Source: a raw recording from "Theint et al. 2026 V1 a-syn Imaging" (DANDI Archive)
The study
Thy1-jRGECO1a mice received an injection into primary visual cortex (V1) of either alpha-synuclein pre-formed fibrils, which seed aggregates like those of Lewy body dementias, or a control solution. They were imaged awake through a cranial window over the following months, to ask how cortical alpha-synuclein pathology affects spontaneous and visually evoked activity.

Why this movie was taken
It is one of many recordings across mice, time points and viewing conditions, not chosen for what it shows. Mouse 284, awake and head-fixed, 6 months after injection; fibrils or control is not stated. Two-photon imaging of upper-layer V1. jRGECO1a, a red calcium indicator, brightens in neurons and their processes when they fire; aggregates are not reported. Left: fluorescence, fixed contrast. Right: same field, dF/F above each pixel's 30th percentile, 0% (black) to +82% (white); faint flickering grain is photon noise. By protocol, gratings drifting in one of 8 directions were shown to the opposite eye for 1 s, with 3 s of gray between; onsets and directions are not in the file. Clip 0 to 59.6 s, 150 frames, each averaging 4 raw frames taken at 10 Hz (0.4 s). Pixels 1.1 µm. Frames rigidly aligned; motion in depth and bleaching uncorrected.

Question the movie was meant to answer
Which cells or processes in this field change in fluorescence during grating viewing, when, where and how strongly?

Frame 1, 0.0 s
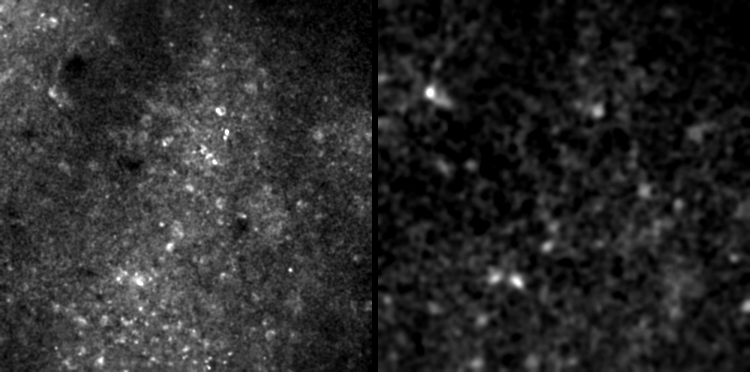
This is a thin plane of upper-layer primary visual cortex, where excitatory neurons sit among a dense felt of dendrites and axons. Spikes open voltage-gated calcium channels, and calcium binding brightens jRGECO1a. Because calcium and the indicator clear over hundreds of milliseconds, the signal reports recent firing rather than single spikes. In mouse V1, many such neurons prefer particular grating directions and also follow running and arousal, so brief gratings should recruit different sparse subsets. The wider study asks whether alpha-synuclein pathology alters that recruitment, but this animal's treatment is unknown and aggregates are invisible here.

At the start, activity is sparse. The strongest signal comes from a compact structure beside a dark, probably vascular gap, with a tapering extension that could be a dendrite of the same neuron. Two neighbouring spots in the lower part of the field are also well above baseline, while a ring-like cell body and a few others are weakly raised. These may carry calcium from firing before the clip began. The cluster of bright puncta near mid-field shows little dF/F, so its brightness is mostly resting fluorescence, possibly indicator accumulated in lysosomes, as known for jRGECO1a. No response can yet be tied to a grating.

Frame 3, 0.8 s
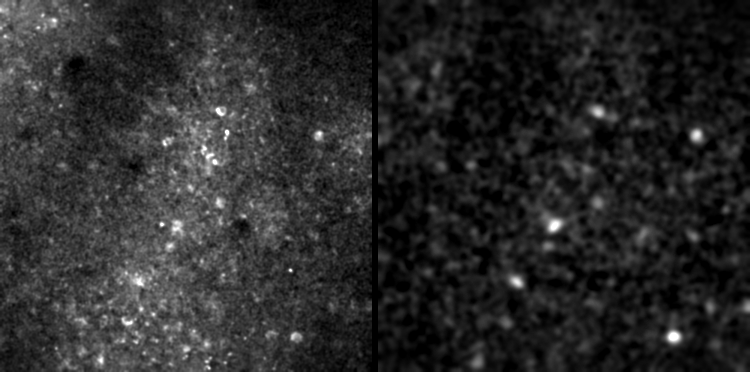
A new, scattered set of neurons has fired while some of the earlier activity dies away, so the active group turns over within a second. By 0.4 s, a cell near the centre and a round cell body low on the opposite side from the starting pair have jumped to the top of the dF/F range. The latter shows a bright rim around a darker centre, as expected when jRGECO1a fills cytoplasm but is largely excluded from the nucleus. Both are just as bright at 0.8 s. In V1 the indicator's signal halves about 0.4 s after a stimulus ends [PMC4846379], so holding level for that long points to continued firing rather than one brief burst. A third cell, toward the far edge, climbs more gradually, probably from later or longer firing.

The structure beside the vessel gap lost about half its signal within 0.4 s, the rate expected of clearance after earlier spikes. One of the lower pair persists while its neighbour fades, so they are probably separate sources. Near-simultaneous onsets in distant cells could reflect a grating or arousal; one episode cannot distinguish them.

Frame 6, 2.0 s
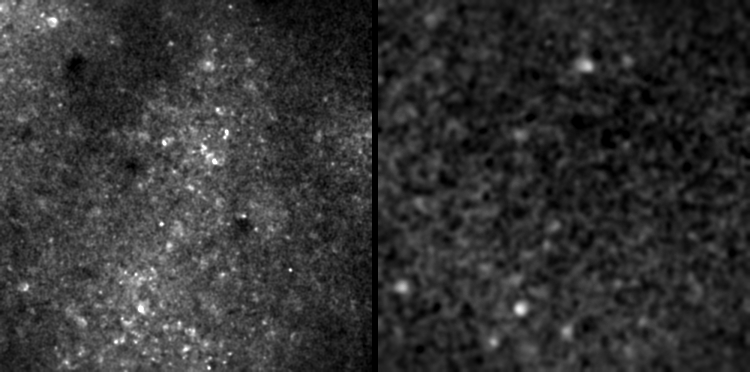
The first active group winds down and a smaller set of neurons takes over, so firing passes among sparse cells rather than building across the population. The central cell stays strong through 1.6 s, too long for decay after a single burst, so it kept firing. It loses more than half its signal by 2.0 s, as expected once spiking stops and calcium is cleared. Its close neighbour, already raised at the start, brightens again at 1.2 s and stays up at 1.6 s with a thin tail, possibly its dendrite.

The surrounding neuropil brightens by about 5% at 1.2 s, dips, and brightens by about 6% at 2.0 s. With the second rise, one upper cell and two lower ones light up, while the far-edge and low round cells have faded. Neuropil sums many dendrites and axons, so shared input reaching the field is the likeliest cause; the resting puncta stay equally sharp, which argues against a depth shift. Grating drive or arousal could deliver that input. A grating's start and end, or spontaneous activity, fit this one episode equally well.

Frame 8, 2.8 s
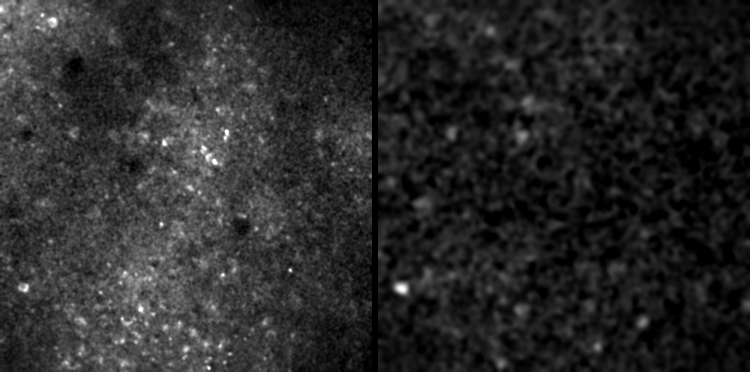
The field falls quiet, and then one neuron fires strongly. By 2.4 s the upper cell and the lower ones active at 2.0 s have dropped well down, and the surrounding neuropil has lost its whole rise with them. Falling spike rates and calcium clearance would produce this decline. The neuropil falls faster than the roughly 0.4 s half-decay measured for cell bodies [PMC4846379], yet the resting puncta stay sharp, so a change of plane is unlikely. Shared input that ends abruptly, perhaps followed by inhibition, would fit better, though a small change in collected light could contribute.

At 2.8 s the cell near the edge, one of the lower cells raised at 2.0 s, rebounds well above its earlier level. Its bright rim around a darker centre marks it as a cell body, and its rise while the neuropil stays low argues for a new burst of its own spikes rather than shared input. A few other cells, in the upper-middle field and low on the far side, rise only weakly. With so few cells recruited, this could be a narrowly tuned grating response or spontaneous firing.

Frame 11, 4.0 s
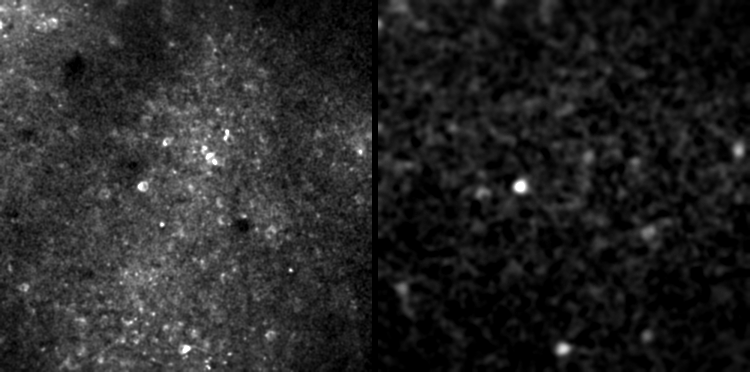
The active set turns over again: the edge neuron winds down and a different cell near the centre takes over. The edge cell is brighter still at 3.2 s, so its burst continued, then more than half of its signal is gone by 3.6 s. It remains weakly raised at 4.0 s, so it has not fallen fully silent. In that same step the central cell body jumps from near baseline to almost the top of the dF/F range and holds there at 4.0 s, suggesting further spikes rather than one brief burst. Its neighbours and the neuropil stay low, arguing against a field-wide surge of input or arousal.

A lower cell rises sharply by 4.0 s and one at the far edge more modestly, while another low cell peaks weakly at 3.6 s and fades. Such staggering could reflect different cells following a grating's onset and offset, or spontaneous firing. The fixed resting puncta are equally sharp at 3.2 and 3.6 s, so the exchange between edge and central cells is probably a real change in firing rather than a shift of the imaged plane.

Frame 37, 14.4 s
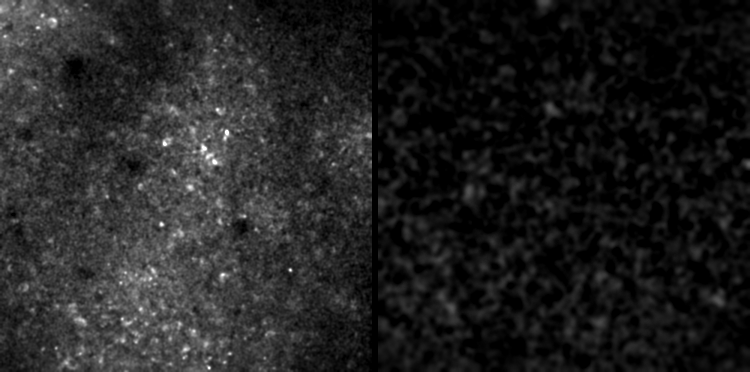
The neuropil has begun to pulse in step with the grating cycle. In the lower field it brightens by about 8 to 13% at 6.0, 10.0 and 14.0 s, 4 s apart and in line with the rise at 2.0 s, and only about half as much or less in the upper field. Regular shared input to a patch of V1 would explain this, as expected if the gratings drive that part of the visual map; in other mouse V1 recordings, neuropil follows gratings more reliably than single cells [PMC5519560]. The puncta stay sharp, so a depth shift is unlikely.

Cells fire more selectively. The central cell holds until 5.6 s and fires again at 7.6–8.4 s, a low cell is strong at 6.8–7.6 s, and a source beside the mid-field puncta at 7.6–8.4, 9.2–9.6, 12.8 and 13.6 s. One side of the puncta cluster lights at 10.8–11.6 s and its neighbour at 12.0–12.4 s, with a cell body beside a small vessel-like gap between them. Part of the cluster is therefore calcium-responsive, so my reading of it as mostly resting signal was too broad. By 14.4 s cells and neuropil are quiet.

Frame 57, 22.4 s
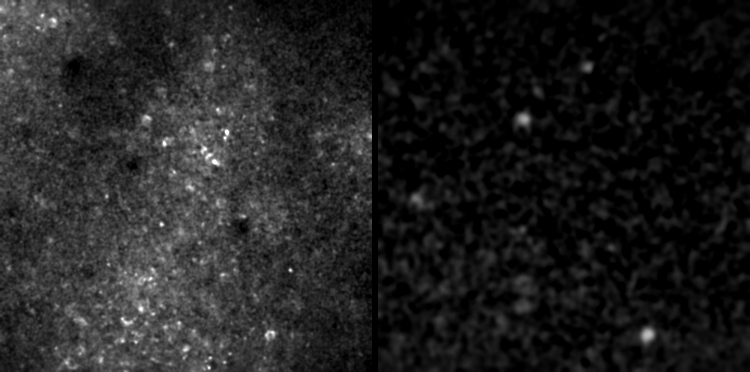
The lower neuropil keeps its 4 s pulse while firing passes among a few neurons. It brightens by about 9 to 10% at 18.0 and 21.6–22.0 s, with an upper cell joining at 18.0–18.4 s; that cell also rose at 2.0, 6.4 and 10.0 s, making it a likely grating follower. The source beside the mid-field puncta fires in the other half of the cycle, at 16.0–16.4, 19.2–19.6 and 20.8 s.

A lower cell body reaches near the top of the dF/F range at 20.0 s, falls low by 20.4 s and is bright again at 21.6 s. Two bursts would explain this, and that spacing is too short for both to be responses to grating onsets 4 s apart; one could be an offset response or spontaneous. Its first fall is steep, but the resting puncta stay sharp, so a depth shift is unlikely. A cell near the opposite edge is strong at 21.6 and 22.0 s. By 22.4 s an upper cell and a rim-bright low cell body rise as the neuropil falls, favouring their own spikes over shared input. The low one is the cell weakly active at 3.6 s and stronger at 11.2 s, about 29 µm from the round cell of 0.8 s.

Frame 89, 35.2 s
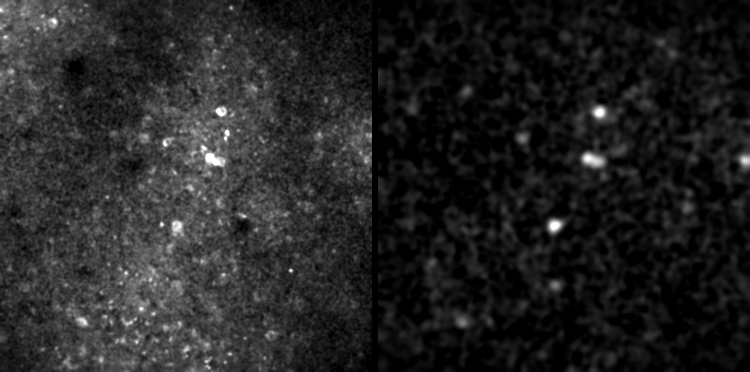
A sharp, nearly synchronous burst recruits several separate neurons just after another neuropil pulse. The lower neuropil brightens weakly at 26.0 s, strongly at 30.0 s, by about 13%, and moderately at 34.0 s. The source beside the puncta fires between those pulses, at 24.0–24.8, 27.6–28.8 and 32.8–33.6 s. Other neurons take single turns: one near the upper vessel gap at 25.2 s, a low far-side cell at 27.2 s, a low cell at 30.4 s, and the edge cell of 2.8 s at 31.2 s.

The mid-field cluster starts to rise at 34.8 s. By 35.2 s it is near the top of the dF/F range, joined by a rim-bright cell body just above it, a cell body nearer the centre and a source at the far edge. The surrounding neuropil rises only slightly, which favours strong firing in chosen cells over a field-wide surge. Resting puncta stay sharp, so a depth shift is unlikely.

The cluster's onset comes 24 s after its earlier one at 10.8 s, six grating cycles later. A preferred direction shown twice would do this, but one matching interval could be chance, and the cells could share recurrent input instead.

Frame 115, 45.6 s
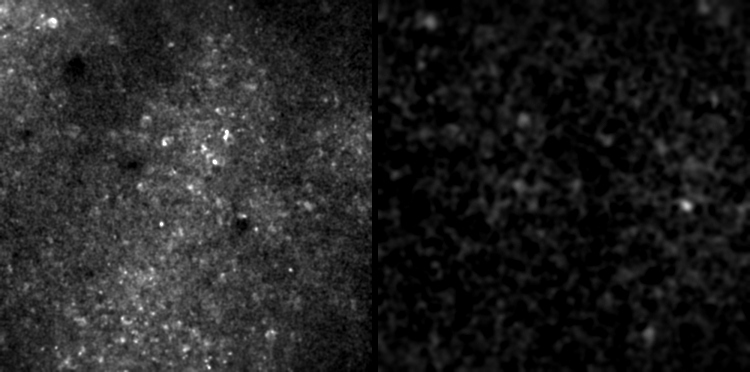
Lower-field neuropil pulses continue on the 4 s cycle, at 38.0 and 42.0 s, with different small groups of neurons firing around them. The burst of 35.2 s peaks at 35.6 s in the rim-bright cell and one side of the cluster. At 40.4–41.2 s another group fires together, including two far-side cells, the source beside the puncta and the rim-bright cell; all have fallen silent by 41.6 s.

At 42.0 s the neuropil brightens by about 8% low in the field, and several lower and far-side cells stand out at 42.4 s. That order, with puncta still sharp, suggests shared visual input preceding local spikes, though arousal could add to it. The low cell of 6.8 s peaks at 43.2 s, about a second after the pulse, as it did then. Scattered cells rise at 44.0 s. The source beside the cluster dominates at 44.4–44.8 s, again more than 2 s after the pulse, so it may follow a different phase of the grating cycle. One far-side cell stays raised from 44.0 to 45.6 s, implying repeated firing.

The cluster holds at least two sources: one side is weakly active at 42.4 and 43.2 s, the other at 44.0 s, so they need not share one response.

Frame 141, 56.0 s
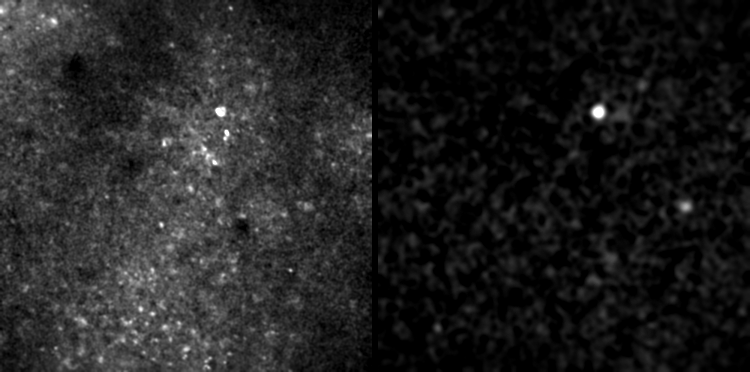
Small groups of neurons keep taking brief turns around the regular neuropil pulses, which now come at 46.0, 50.0 and 54.0 s, and by 56.0 s strong firing is concentrated in one cell. The upper cell that tends to rise with the pulse does so at 50.0 s. The source beside the puncta fires late in its cycle again, strongly at 48.4 s and weakly at 51.6 s.

At 52.4 s two cells on the side away from the cluster peak with one toward the opposite edge, and have largely faded by 52.8 s. At 53.6 s the central cell of 4.0 s is near the top of the range, alongside two lower cells. It fades by almost half at 54.0 s even as the neuropil rises, so field-wide dimming does not explain its loss.

At 55.2 s cells, neuropil and resting puncta all dim together by roughly a tenth and recover within 0.4 s. The puncta keep their pattern, so this is probably a brief loss of light, optical or from blood absorption, rather than silencing or a large depth shift. From 55.6 s the rim-bright cell above the cluster climbs, saturating at 56.0 s while the neuropil stays low, favouring its own spikes. It fired at 35.2, 40.8 and 48.4 s too, so its timing is irregular.

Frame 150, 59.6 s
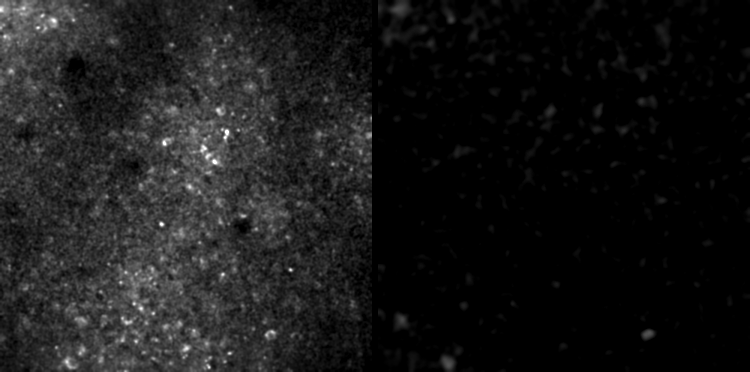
The strongly firing neuron falls quiet, one more neuropil pulse passes, and the population ends in weak activity. The cell above the cluster drops from the top of the dF/F range to about half by 56.4 s and to near baseline by 56.8 s. That is the pace of calcium and indicator clearance, so its burst was brief.

The source beside the mid-field puncta, an upper cell and a low cell rise modestly at 57.2 s. The neuropil lifts diffusely at 57.6 s, peaks at 58.0 s, about 8% up in the lower field, and is raised mainly low in the field at 58.4 s, with a few weak cells there. This is the fifteenth such pulse 4 s apart, so visual drive fits better than irregular arousal. It falls sharply by 59.2 s; resting puncta stay sharp, so a depth shift is unlikely. At 59.6 s the low rim-bright cell of 22.4 s rises weakly alone amid quiet neuropil, favouring its own spikes.

The neuropil thus follows the grating period throughout, while most cells fire sparsely and irregularly. Without onset times, the pulse cannot be assigned to a grating's start or end.

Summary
In this plane of V1, spikes admit calcium, jRGECO1a brightens, and the signal fades as calcium is cleared and the indicator releases it. Two kinds of activity ran side by side. The neuropil brightened every 4 s, at 2, 6, 10 and so on to 58 s, by about 5–13% low in the field and on average less than half as much at the top. Single cells fired more strongly but sparsely, passing activity between small groups: scattered cells at 0.4–2.0 s, an edge cell at 2.8–3.2 s, a central cell at 3.6–5.6 s, several cells with the mid-field cluster at 35.2 s, a group at 40.8 s, and the cell above the cluster at 55.6–56.0 s.

A source beside the mid-field puncta fired in most cycles, always outside the pulse. Resting puncta stayed sharp throughout, so depth shifts explain little; at 55.2 s everything dimmed briefly, probably a loss of light. The animal's treatment remains unknown.

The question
The movie answers partly. The best candidate for a grating response is the lower-field neuropil pulse: it peaks within one 0.4 s sample of the same phase in all 15 cycles, matching the protocol's 4 s period. About 40% of active sources (32 of 77) have their strongest rhythm near 4 s, compared with 6 of 88 in this mouse viewing a black screen at 8 months. An upper cell (2.0, 6.4, 10.0, 18.0, 22.4, 34.4, 38.0, 50.0 s) rises with or just after the pulse in about half the cycles, and a low cell about 0.8 s after it (for example 6.8, 14.8 and 43.2 s). The source beside the puncta (4.4, 8, 12.8, 16, 20.8, 24, 28, 33, 37.6, 40.8, 44.4, 48.4, 51.6 and 57.2 s) comes 1.2–3.6 s after it. Many of the strongest bursts, some reaching the +82% display ceiling, show no clear rhythm; two neighbouring low cells, one at 0.4–1.2 s and one at 3.6, 11.2, 22.4, 53.6 and 59.6 s, are examples. Without onsets and directions, latency and tuning are not established.

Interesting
1. The neuropil pulse is stronger in the lower field and lasts longer there. Gratings may drive that part of the visual map more, or it may hold more responsive axons and dendrites. Small vessel gaps brighten too, so scattered or leaked screen light may add a share. Confidence is high for the period, moderate for visual drive. Align to stimulus times, map retinotopy, and record with the laser off.

2. The source beside the puncta is silent at the pulse and for 0.8 s after it in every cycle, then fires with variable size. It could respond to the other edge of the grating, be suppressed by the drive that lifts the neuropil, or have its own slow rhythm. It sometimes rises twice, for example at 8 and 9.2–9.6 s or 48.4 and 49.2 s. Confidence is moderate for the phase, low for its cause. Vary grating duration, use the 10 Hz data and compare with gray-screen recording.

3. Cells follow the pulse at different delays: the upper cell with it, the low cell about 0.8 s later, and several cells 0.4 s after the pulse at 42.0 s. Shared input may recruit neurons in sequence, though arousal linked to each grating could do the same. Confidence is low. Record running and pupil size, and add a calcium-insensitive reference fluorophore.

